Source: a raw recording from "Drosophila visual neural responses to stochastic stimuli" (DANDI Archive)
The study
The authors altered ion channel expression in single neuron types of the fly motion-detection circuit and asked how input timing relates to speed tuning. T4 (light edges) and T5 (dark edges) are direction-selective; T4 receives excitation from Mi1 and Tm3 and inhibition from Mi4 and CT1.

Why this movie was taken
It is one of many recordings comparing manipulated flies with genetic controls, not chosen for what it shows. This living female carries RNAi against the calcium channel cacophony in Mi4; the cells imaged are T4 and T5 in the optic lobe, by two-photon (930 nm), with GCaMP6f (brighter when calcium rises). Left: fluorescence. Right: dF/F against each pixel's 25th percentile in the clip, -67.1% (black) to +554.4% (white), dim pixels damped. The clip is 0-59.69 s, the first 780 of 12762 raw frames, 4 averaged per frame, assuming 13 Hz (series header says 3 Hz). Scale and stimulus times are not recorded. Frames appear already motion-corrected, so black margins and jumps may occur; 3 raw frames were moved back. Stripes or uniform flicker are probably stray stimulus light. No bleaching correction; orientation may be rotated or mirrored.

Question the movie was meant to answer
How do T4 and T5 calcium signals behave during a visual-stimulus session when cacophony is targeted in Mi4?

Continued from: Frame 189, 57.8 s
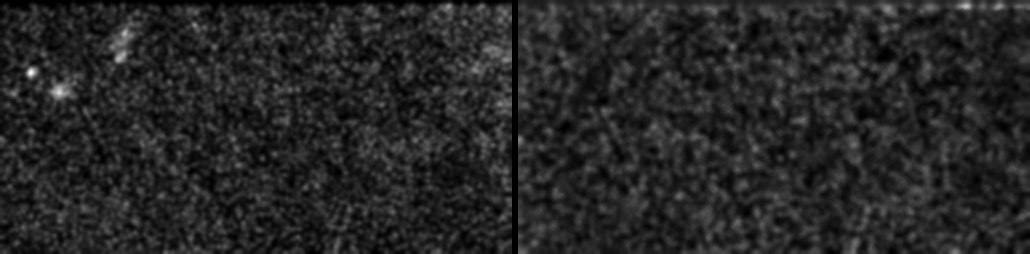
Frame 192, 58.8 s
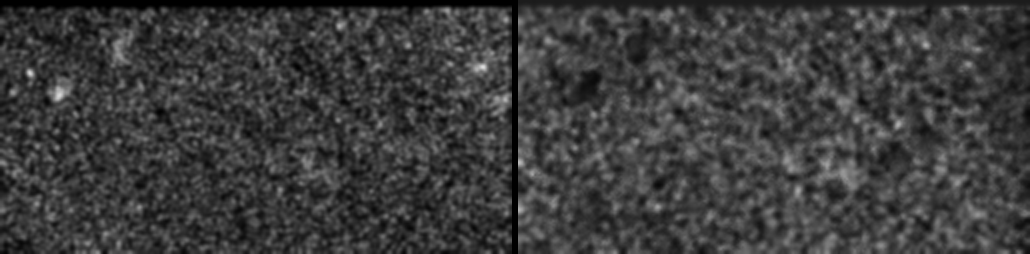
T4 and T5 may be starting a fifth response as the probable stray light returns. It has been rising since about 56.5 s, and dF/F climbs steeply across the whole field from 57.8 to 58.8 s; by 58.8 s both long-labelled neurites are dark against it, as expected when even light is added over a bright baseline. They also change shape and one dims, so a small brain or focus shift probably deepens those patches; inhibition need not be involved.

By 58.8 s a diffuse patch mid-neuropil stands slightly above its surroundings in fluorescence and dF/F, near a short streak seen at 58.5 s. These could be arbors beginning to fill with calcium, much as the third wave began soon after light returned, but the signal is still close to noise. The thin streak at 57.8 s is not sustained and was probably noise.

Light has now begun rising near 8.3, 32.3 and 56.5 s, about 24 s apart, suggesting a repeating stimulus. This rise follows the steep course of the first brightening more closely than the slower third-wave one, so the sequence may be returning to its first edge. If a light edge is coming, T4 would be favoured, but the Mi4 knockdown remains untested.

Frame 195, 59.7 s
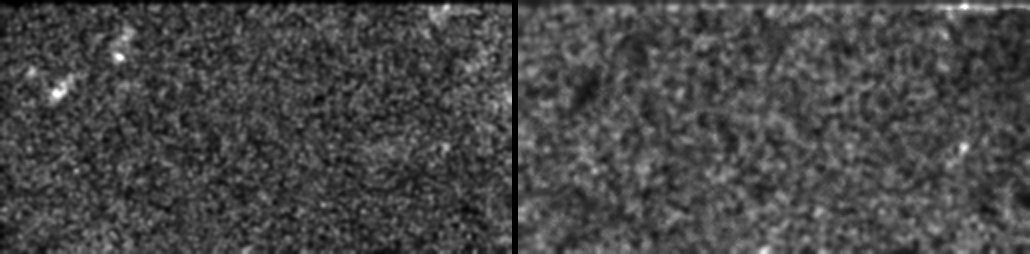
T4 and T5 do not develop a clear fifth response before the clip ends. The diffuse mid-neuropil patch at 58.8 s is lost in the noise by 59.1 s, so that possible start of calcium entry was probably noise. Compact spots at 59.4 and 59.7 s lie in different places, so they are not one neurite filling. A patch at the margin near the haze brightens by 59.7 s, but the adjoining rim also brightens as the margin shifts, so movement of labelled tissue into view is as likely as firing.

The long-labelled neurites regain their shape yet stay dark in dF/F while the field remains raised, supporting added light and a small brain or focus shift over inhibition. The returning light retraces the first brightening almost exactly, 48.7 s later, and by 59.7 s has reached only the stage it had near 11.0 s, about 0.7 s before the first response began. If the same edge is being shown again, silence here is expected and says nothing about a lost response. Four transient responses near light changes show that these cells can respond, but without a control or stimulus record the effect of Mi4 cacophony RNAi remains unknown.

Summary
T4 and T5 compare inputs from neighbouring points in space, so an edge moving in their preferred direction depolarizes them and admits calcium. T4 reports light edges and T5 dark ones. In other work, Mi4 inhibits T4 (PMC7069908), and cacophony is essential for fast transmitter release (PMC11828482).

Here the neurites stayed near rest, barely visible, apart from four brief episodes. The first, about 11.7 to 13.8 s, passed from a branched process near the margin to deeper clusters (12.6 s). Others ran from about 23.4 to 26 s, 33.5 to 35.7 s and 45.2 to 48.5 s, when a patch near the haze faded last (48.0 s). Groups filled and cleared in sequence, probably as edges crossed neighbouring receptive fields.

Probable stray light rose before and during the first and third episodes and fell around the second and fourth, repeating about every 24 s. Bright and dim plateaus were quiet. Light rose again from about 56.5 s, but by 59.7 s it had only reached the stage it had just before the first response. The jump at 7.7 s was probably brain movement.

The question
The movie answers this partly. In this fly, T4 and/or T5 produce brief, local calcium rises that move between neurite groups and return to rest within seconds. The 12.6 and 48.0 s frames show activity; the 0.0 and 33.2 s frames show near-rest states under lower light. The cells are therefore not silenced or continuously active.

The movie does not show what cacophony RNAi in Mi4 changes. It has no control, stimulus record or check of the knockdown, T4 and T5 cannot be separated, and the frame rate is uncertain. In clips from two other Mi4 knockdown flies and three control-label flies, activity peaks near the same times (about 11 to 13, 24 to 25, 33 to 35 and 46 to 48 s), most clearly in one fly of each kind. Sequential responses are therefore not peculiar to this fly or to the knockdown, but so few flies, imaged at different places, cannot reveal a difference. Responses near dimming may be T5, which lacks direct Mi4 input. Direction selectivity and speed tuning cannot be measured.

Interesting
1. Two neurite groups advanced roughly in parallel near 24 and 34 s, with smaller groups active elsewhere. They could be two retinotopic layers or T4/T5 subtypes viewing one edge. I am fairly confident of the sequences, but unsure of the layers. Mapping receptive fields with small moving bars and an anatomical stack would test this.

2. The brightest neurites showed no convincing response, while responding ones were almost invisible at rest. The brightest process also lost about a third of its peak brightness from the first to the last dim period while its neighbour did not, which suggests slow focus drift more than bleaching. The bright ones may be overloaded with sensor, unhealthy, or tuned to motion not shown. I am confident of the contrast, but not its cause; added light and movement also hide small changes in them. Testing all directions, with a calcium-independent red marker, would help separate these explanations.

3. The main sweeps paired by direction rather than by brightness change. The first (brightening) and second (dimming) ran from the margin inward through partly overlapping sites; the third (brightening) and fourth (dimming) ran from deep toward the margin. A light and then a dark edge may have moved one way, followed by a pair moving the opposite way. In other work, T4 and T5 subtypes sharing a preferred direction end in the same lobula plate layer (PMC7069908), which would explain sites shared by a light and a dark edge. One other knockdown fly and one control show the same pairing more clearly. I am confident of the sweep directions, moderately of this explanation. Logged edges in every direction, with T4 and T5 labelled separately, would test it.

